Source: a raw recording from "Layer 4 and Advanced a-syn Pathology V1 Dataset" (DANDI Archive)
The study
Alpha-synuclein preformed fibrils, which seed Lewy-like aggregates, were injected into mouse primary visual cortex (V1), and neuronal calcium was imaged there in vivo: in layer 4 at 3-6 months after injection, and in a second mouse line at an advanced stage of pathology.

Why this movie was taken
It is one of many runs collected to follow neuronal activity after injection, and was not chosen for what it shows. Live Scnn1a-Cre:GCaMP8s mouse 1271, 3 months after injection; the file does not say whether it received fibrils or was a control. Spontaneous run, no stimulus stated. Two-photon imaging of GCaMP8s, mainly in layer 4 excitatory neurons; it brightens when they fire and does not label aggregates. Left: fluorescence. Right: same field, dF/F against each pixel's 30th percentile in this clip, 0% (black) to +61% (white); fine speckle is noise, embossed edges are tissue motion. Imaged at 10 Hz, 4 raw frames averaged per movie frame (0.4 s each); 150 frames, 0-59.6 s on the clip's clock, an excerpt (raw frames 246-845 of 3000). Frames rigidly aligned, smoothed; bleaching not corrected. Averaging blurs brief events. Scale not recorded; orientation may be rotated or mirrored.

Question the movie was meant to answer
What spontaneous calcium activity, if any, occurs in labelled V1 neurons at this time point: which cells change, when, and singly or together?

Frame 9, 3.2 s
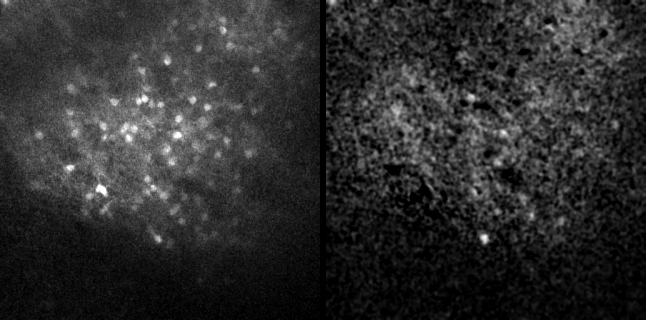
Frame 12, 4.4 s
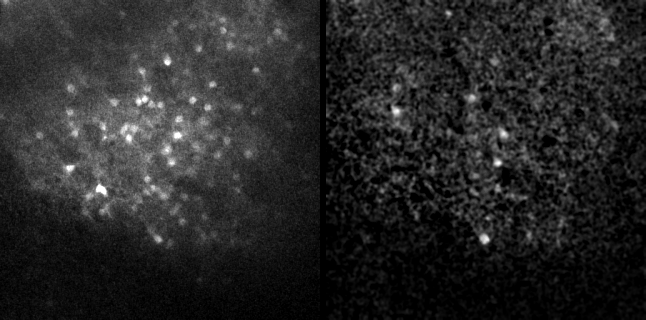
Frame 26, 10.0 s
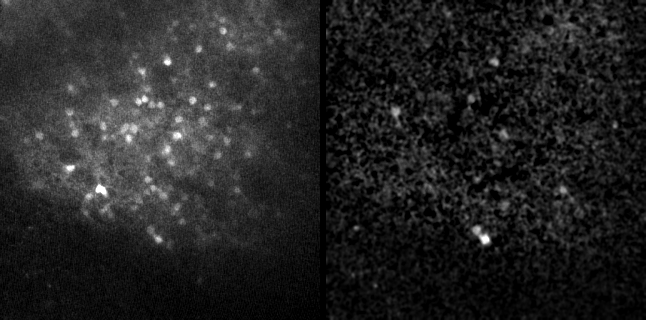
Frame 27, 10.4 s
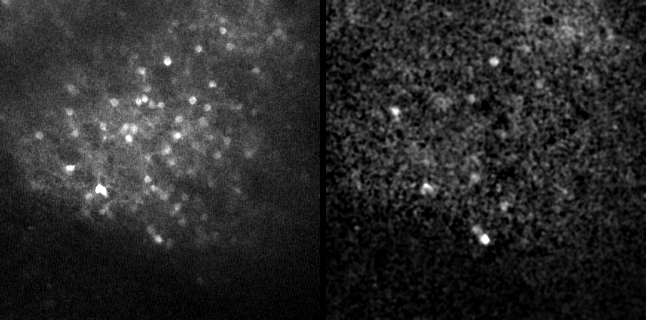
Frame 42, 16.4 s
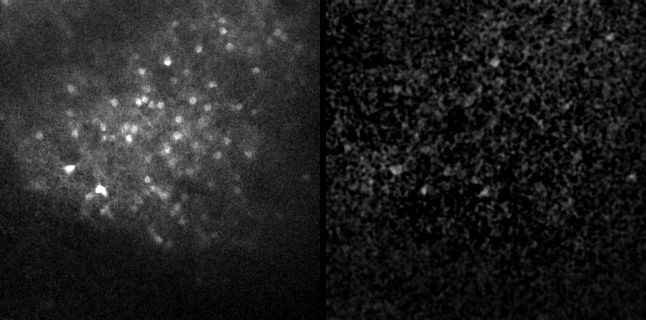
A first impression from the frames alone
Neurons that fire late sit below their own baseline early, as persistent dark spots. Seen: compact dark dF/F spots recur in the same places through about the first 12-15 s (clear at 4.4-11.6 s). They appear to coincide with somata that later stand out: right-central at 30.4 s, upper-central at 42.4-49.2 s, the cell beside the brightest soma from about 28.8 s, and the top-edge soma at 49.2 s. In raw fluorescence the cell beside the brightest soma is hard to see early and plain later. My notes read such patches as displacement edges, but their persistence and match to later-active somata fit that poorly. Uncorrected bleaching would make early frames brighter, so these cells brightened against the trend. Inference: either these neurons moved from a low to a higher calcium and firing state over tens of seconds, or slow axial drift brought them into focus. Drift would also affect the apparent handover from lower-edge cells to the brightest-soma group.

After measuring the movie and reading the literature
Late-brightening neurons begin as dark spots
Four brain cells that brighten about a third to halfway into a one-minute recording look like dark spots before that, because each is compared with a baseline set mostly by its later, brighter state; whether they brightened by firing more or by drifting into focus cannot be decided from this clip.

The deciding test cannot be run: without a z-stack or a calcium-insensitive channel, a cell firing more and a cell drifting into focus look much alike here. The cause is therefore untested.

What is seen is solid for four cells. All four dark spots lie on cell bodies, each darker than its surround in at least 39 of the first 40 frames. They then brighten by 25-55% relative to nearby tissue, against 4-5% frame noise, and after 30 s none returns to its early level. The cell beside the brightest soma is visible throughout. These four were picked because they show the pattern. Across the clip 9 of 182 cells meet a strict early-below-baseline criterion, against at most 5 in shifted controls. Only 32% of displayed dark spots match later-bright spots, against 21% for random somata.

Why do they look dark? The panel's baseline is each pixel's 30th percentile over this excerpt. A cell brighter for most of the minute must sit at or below that level beforehand, and negatives are drawn black. I first blamed the fading tissue, but removing the fading leaves the spots dark in 38-40 of 40 frames, with less contrast. Baseline and excerpt therefore decide how the change is drawn; the underlying rise is also in the raw fluorescence. A different excerpt could move the baseline. Four-frame averaging hides brief events and could merge them into a raised floor; rigid alignment does not correct depth. Darkness is no evidence of inhibition.

Why do they brighten? Each of the four shows an event standing 3.6-7.7 noise SD above the slow trend, consistent with calcium activity, and adjacent cells can change in opposite directions. But the raised floor persists, and only right-central comes near its early level, at 26-28 s. Tissue texture and lateral position creep over the same period, suggesting some drift. Against that, texture changed least in this movie, time-reversed texture fits as well, and texture follows the cells closely in only 3 of 5 movies. A mixture is preferred, without confidence.

Similar early-below-baseline cells occur in all four other movies measured, above the shifted control in three. Treatment is unknown, so nothing links this to synuclein. The nearest opened paper, PMC7318612, documents opposite-sign changes caused by depth motion in mouse visual cortex. What is left as new is only this instance, in layer 4 somata. A sustained shift in firing remains possible; all 3000 frames plus a z-stack would test it.

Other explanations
Sustained rise in firing without material drift (about 35%). For: the floor stays raised in 4 of 4; a neighbour of the upper cell falls while the cell between is flat; texture changed least of five movies overall (0.962 start-to-end, comparable to a lateral shift under 1 px). Against: the texture and position creep; cells chosen for rising must share a slow trend (r 0.90-0.93), and their fast correlations are only -0.07 to 0.23.
Axial drift alone (about 15%). For: raised floors, opposite-sign changes, texture creep. Against: residual events in 4 of 4; right-central drops from 1.00 to 0.84 at 26-28 s, near but above its early 0.80, then rises again. This is 1 of 4: top drops only partly (0.94 to 0.85; early 0.78), upper and beside do not return.
Display or bleaching alone (about 3%): wrong sign for the raw rise, and the spots survive fading removal.
Displacement edges (about 2%): spots are on somata and difference images are mostly single-signed.
Saturation: upper and top reach the display ceiling (44% and 20% of ROI pixels in events), so their rise may be underestimated.

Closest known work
Nearest: PMC7318612 (opened, passages). In mouse V1, axial motion raised the signal of one bouton and lowered another over a 60 s trace; shifts up to 5 µm were common; negative shifts show only with a suitable baseline. Differs: boutons, locomotion, a reference volume that allows correction. Left as new: only this instance in layer 4 somata, with the cause unresolved.
PMC8643497 (opened, passages): S1 layer 2/3 nine months after striatal fibrils; more spontaneous activity and synchrony. It subtracts a sliding 8th percentile, which would remove slow changes. Different area and layer.
PMC5766587 (not opened, abstract): anti-correlated ensembles and firing fluctuations up to tens of seconds in isolated mouse somatosensory cortex.

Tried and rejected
My earlier view that fading tissue is the main cause of the dark spots was tested and failed: they survive fading removal in 38-40 of 40 frames. After local normalisation, 12 early spots lay below baseline against 2 late, also against it.
My earlier claim that two cells return to floor at 26-29 s was partly a dip shared with the surround (ring 0.92-0.96); normalised, only right-central comes near.
Footprint match of slow change to transient (r 0.82-0.93) and soma width do not separate drift from calcium: changing cells widen by a median 0.33 px against 0.31 px scatter in stable cells, and fast events also widen cells, with wide errors.
Static spots outside the labelled region: too noisy. Fast fluctuations along the slow pattern exceed 94% of sign-random and all permuted patterns, and correlate weakly with texture (0.28): activity or jitter. Changes show no spatial gradient, which is neutral.

